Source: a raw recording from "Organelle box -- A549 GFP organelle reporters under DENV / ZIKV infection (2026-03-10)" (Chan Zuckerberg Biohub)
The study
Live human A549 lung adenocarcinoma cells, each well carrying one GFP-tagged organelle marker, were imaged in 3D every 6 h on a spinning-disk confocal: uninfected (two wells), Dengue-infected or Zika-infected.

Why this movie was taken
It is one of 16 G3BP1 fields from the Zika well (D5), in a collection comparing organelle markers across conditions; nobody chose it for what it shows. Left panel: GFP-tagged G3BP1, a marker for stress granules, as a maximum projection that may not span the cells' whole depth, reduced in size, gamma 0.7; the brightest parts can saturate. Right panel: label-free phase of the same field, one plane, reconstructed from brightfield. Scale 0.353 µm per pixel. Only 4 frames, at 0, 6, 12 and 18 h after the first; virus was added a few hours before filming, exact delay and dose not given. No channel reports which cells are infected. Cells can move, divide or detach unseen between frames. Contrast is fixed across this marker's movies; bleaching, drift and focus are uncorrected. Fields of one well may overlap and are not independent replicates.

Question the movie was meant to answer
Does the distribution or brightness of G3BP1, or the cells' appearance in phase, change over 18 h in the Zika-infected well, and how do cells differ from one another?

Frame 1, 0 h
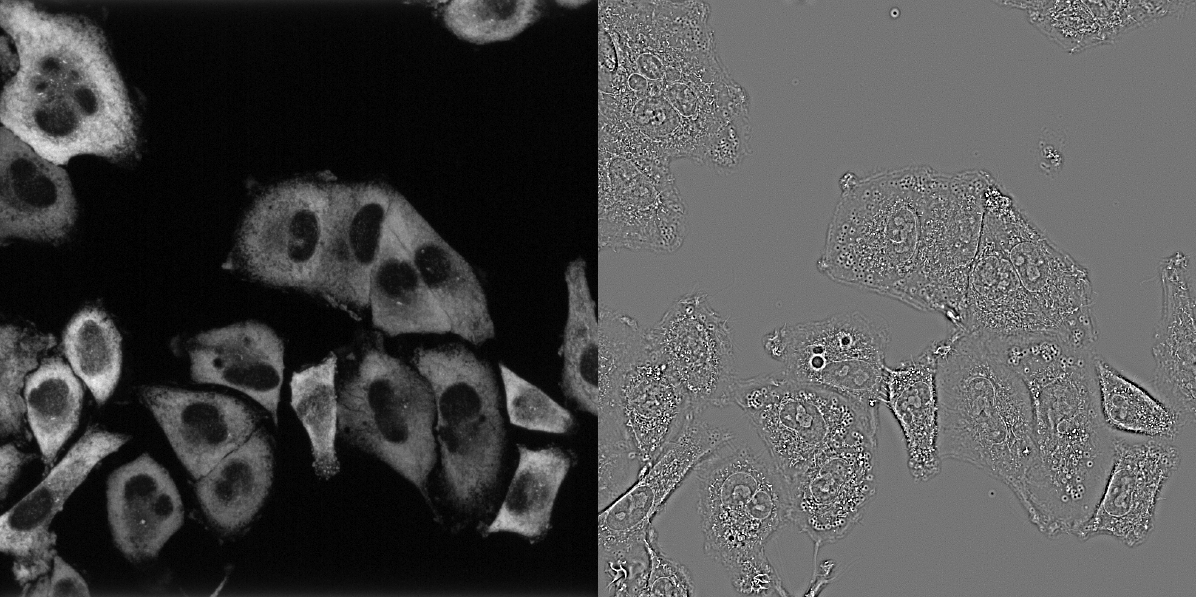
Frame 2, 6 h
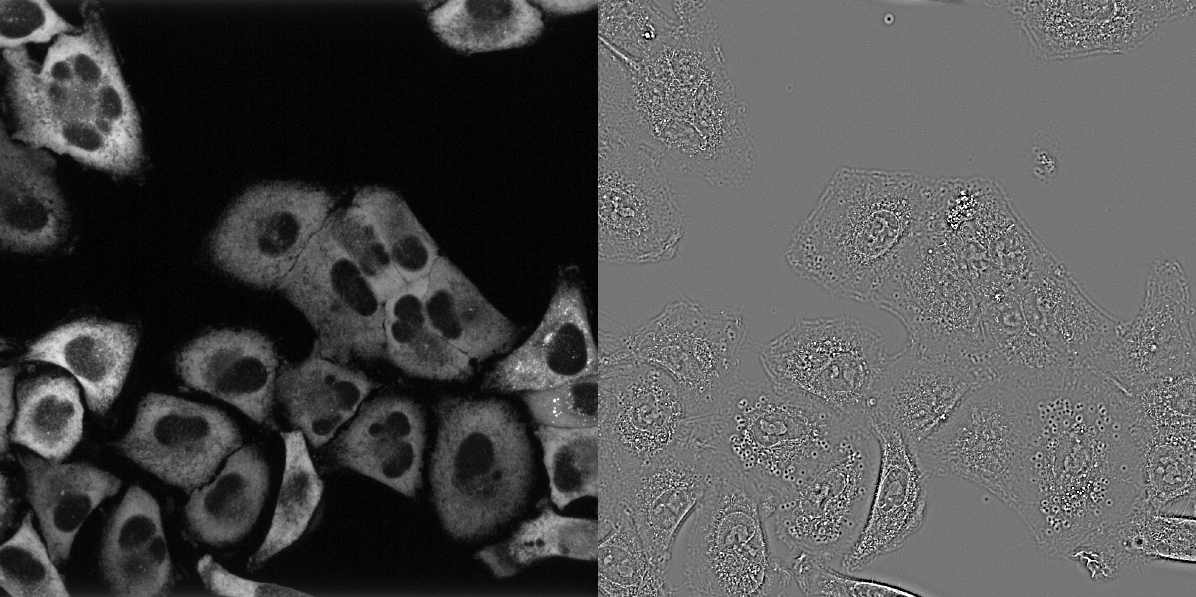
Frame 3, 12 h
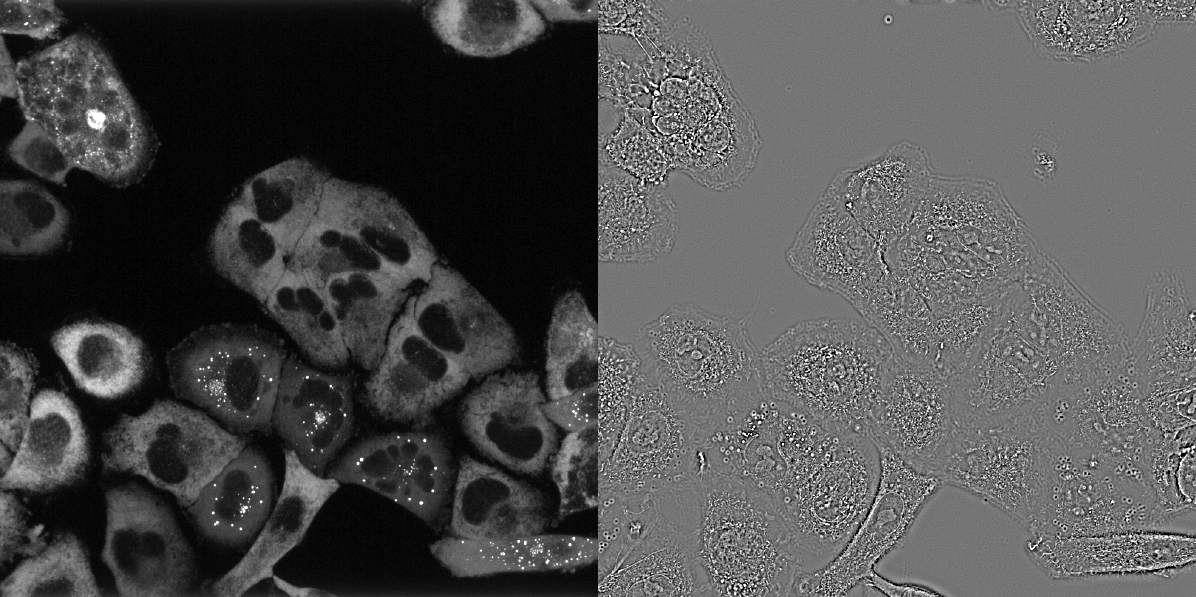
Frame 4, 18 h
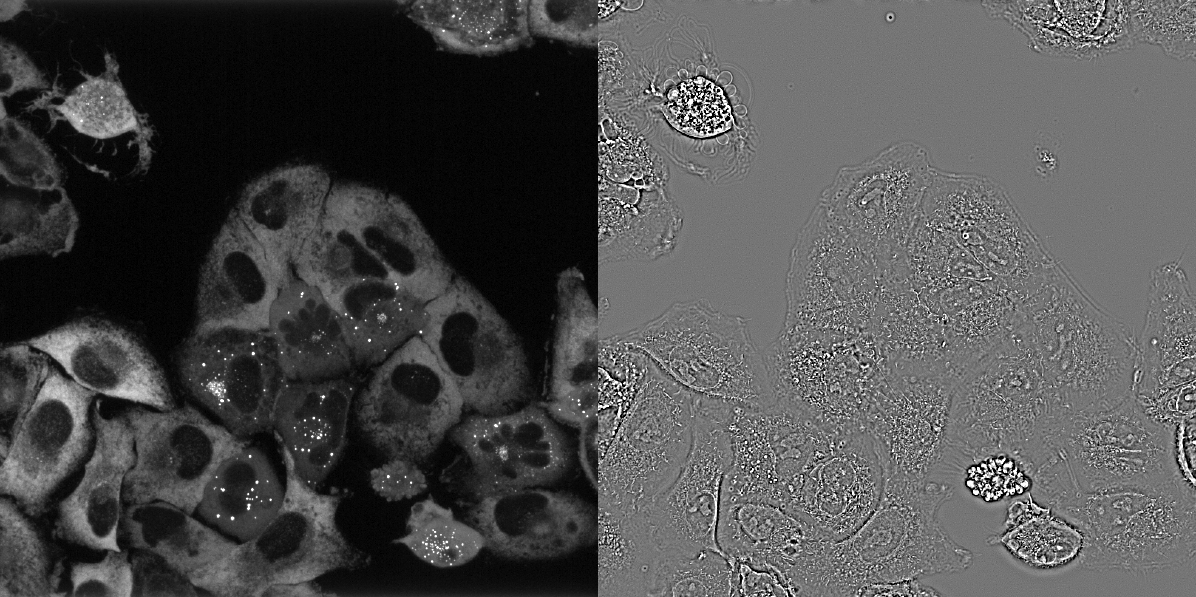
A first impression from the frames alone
Nuclei split into rosettes over the same intervals in which G3BP1 foci appear, possibly in three cells. Seen: one nucleus goes from about three to about eight G3BP1-excluding compartments as foci appear by 12 h; a central-cluster nucleus goes from about three lobes to seven or eight as foci appear by 18 h. The many-lobed cell with foci at 18 h sits almost exactly where a diffuse cell with one kidney-shaped nucleus lay at 12 h, so it may be a third case. Known: flaviviruses remodel perinuclear ER and rearrange the cytoskeleton, which can indent nuclei. Inference: the force that lobulates the nucleus and the trigger for condensation may share an upstream cause, such as a growing juxtanuclear compartment or microtubule reorganisation. Against this, some responders have smooth or crescent nuclei, lobed diffuse cells exist here, and uninfected fields also have lobed nuclei.

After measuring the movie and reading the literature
Many-lobed nuclei not shown tied to G3BP1 foci
In a Zika-treated well a few cells' nuclei look many-lobed as G3BP1 clumps appear, but by 18 h lobed nuclei were about as common in cells without clumps (21 of 65) as in cells with them (8 of 21), so a specific link is not shown, although an earlier time point in two fields leaned towards one.

The tests this claim most needs were not available or not run: lobe counts in tracked cells before and after the first focus, a nuclear marker and an infection marker. What follows is therefore a comparison of cells at fixed times.

The first reader saw nuclei break into rosettes over the same intervals in which G3BP1 condensed, and proposed a common upstream cause. Two of the three named cells hold up. One goes from about three G3BP1-dark lobes at 6 h to about eight at 12 h as foci appear; another from three by eye at 12 h to six or seven at 18 h with foci. The third cannot be tracked securely.

A specific link to foci is not shown. At 18 h, over four Zika fields, three or more lobes were counted in 8 of 21 cells with foci and 21 of 65 diffuse cells (p=0.79), and in 5 of 15 and 19 of 52 without the main movie. The main movie's top-left cell was a six- or seven-part rosette at 6 h with mostly diffuse G3BP1, and gained foci at 12 h. The second rosette cell appears newly divided; its probable sister gained foci in the same interval while its nucleus went from lobed to smooth. ZIKV_11 holds many-lobed diffuse cells from 0 h.

Some counts go the other way. At 12 h, in the two Zika fields counted, 5 of 6 cells with foci were lobed against 13 of 39 diffuse cells, and in the main movie at 18 h 3 of 6 against 2 of 13. The numbers are small and include the cell that prompted the claim, but a transient link is not excluded. Seeds were not blind. A maximum projection can turn one folded nucleus into apparent separate lobes, and vacuoles or swollen ER may be counted as lobes.

Lobation may be more common in this Zika well: 21 of 65 diffuse cells against 7 of 46 uninfected cells (p=0.048), a weak difference from one Zika well. Lobed nuclei, including apparent daughter pairs, also occur without virus, so ordinary A549 division contributes.

The record has no paper. The nearest paper opened describes Zika's juxtanuclear viroplasm bending the nucleus into a bean shape (PMC8699624); another shows caged replication clusters in A549 cells and stress granules in about 30% of West Nile-infected A549 cells (PMC13288479). Only the rosette form was not found.

Seen: the shape changes and foci. Inferred: division, identity and death of cells, and indentation by a viral compartment. Untested: any mechanism.

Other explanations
1. Shared upstream force and trigger, the first reader's reading: about 15%. For: cells A and B, and the 12 h excess, 5/6 versus 13/39. Against: no excess at 18 h, 8/21 versus 21/65; lobes before foci in the top-left cell; 13/21 cells with foci at 18 h have fewer than three lobes. A broad shared cause, infection itself, is not excluded.
2. Post-mitotic or heritable A549 lobation with no viral part: about 15% as sole cause, likely contributor. For: apparent daughter pairs are lobed in uninfected2_10 at 18 h; 7/46 uninfected cells have three or more lobes; B is probably newborn. Against: full rosettes by eye only in Zika fields.
3. Pre-death nuclear fragmentation in some cells: about 5% as sole cause. For: three rosette sites (top-left cell, A, ZIKV_11 at (340,130)) hold or adjoin rounded or dead-looking bodies by 18 h. Against: identities inferred for two; the top-left cell stayed lobed and attached for at least 6-12 h.
4. Some dark compartments are vacuoles or swollen ER, not nucleus: not excluded. Irregular dark rings outside the nucleus in diffuse Zika cells at 18 h (ZIKV_11, ZIKV_14, ZIKV_10) can raise the diffuse count and so hide an excess in cells with foci.
5. Projection and display: a maximum projection of unknown depth can hide thin links, so lobes of one folded or tilted nucleus can appear as separate compartments; cytoplasm above or below can fill parts of a nucleus; and falling diffuse GFP lowers contrast in cells with foci. It could have changed lobe counts. Drift or focus is unlikely to explain A and B, since neighbours in the same frames stay smooth. Six-hour spacing can make separate events look simultaneous.

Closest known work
Nearest, PMC8699624 (opened): in Zika-infected cells the ER gathers into a toroidal juxtanuclear viroplasm by 24 h and the nucleus is 'typically distorted into a concave bean-like shape' beside it. Same: nuclear indentation by a juxtanuclear compartment. Differs: bean, not rosette; fixed SNB-19 cells; the passages read do not relate it to G3BP1. Left as possibly new: only the rosette form in live A549 cells, unproven.
PMC13288479 (opened): A549 cells with WNV/ZIKV cluster replication vesicles at the MTOC in vimentin and microtubule cages; p-eIF2α in 30-40% of infected cells at 24 hpi, G3BP1 granules in about 30% of WNV-infected cells. Same cell line; consistent with only some cells forming foci; no lobe count in passages read.
PMC10766649 (opened): SUN2 links cytoskeleton and nucleoskeleton in flavivirus replication, including A549; no lobation in passages read.
PMC13517270 (opened): NS3 alone builds a juxtanuclear compartment with a microtubule cage; no lobe count in passages read.
PMC11891074 (opened): review of vimentin and microtubule cages in Zika. PMC7381349 (opened): organelle changes, no lobation in passages read.
PMC6613768 (abstract only): Zika disrupts arsenite-induced stress granules. PMC10830107 (abstract only): G3BP1-dependent condensation of Zika RNA.

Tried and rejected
A field-wide automatic lobe/foci measure: the focus threshold picked up noise in bright uninfected cells and the mask took cell borders; discarded. Seeded per-cell counts replaced it; they find the visible rosettes (8 and 6) and read 1 in most smooth nuclei, but sometimes include neighbours. 12 h counts were made in only two Zika fields. Phase was too coarse to confirm each lobe as nucleus. Phase registration was unreliable; tracking was by position and shape. The last literature search was refused because the quota was spent. Tracked before/after lobe scoring and the Dengue fields were not done.

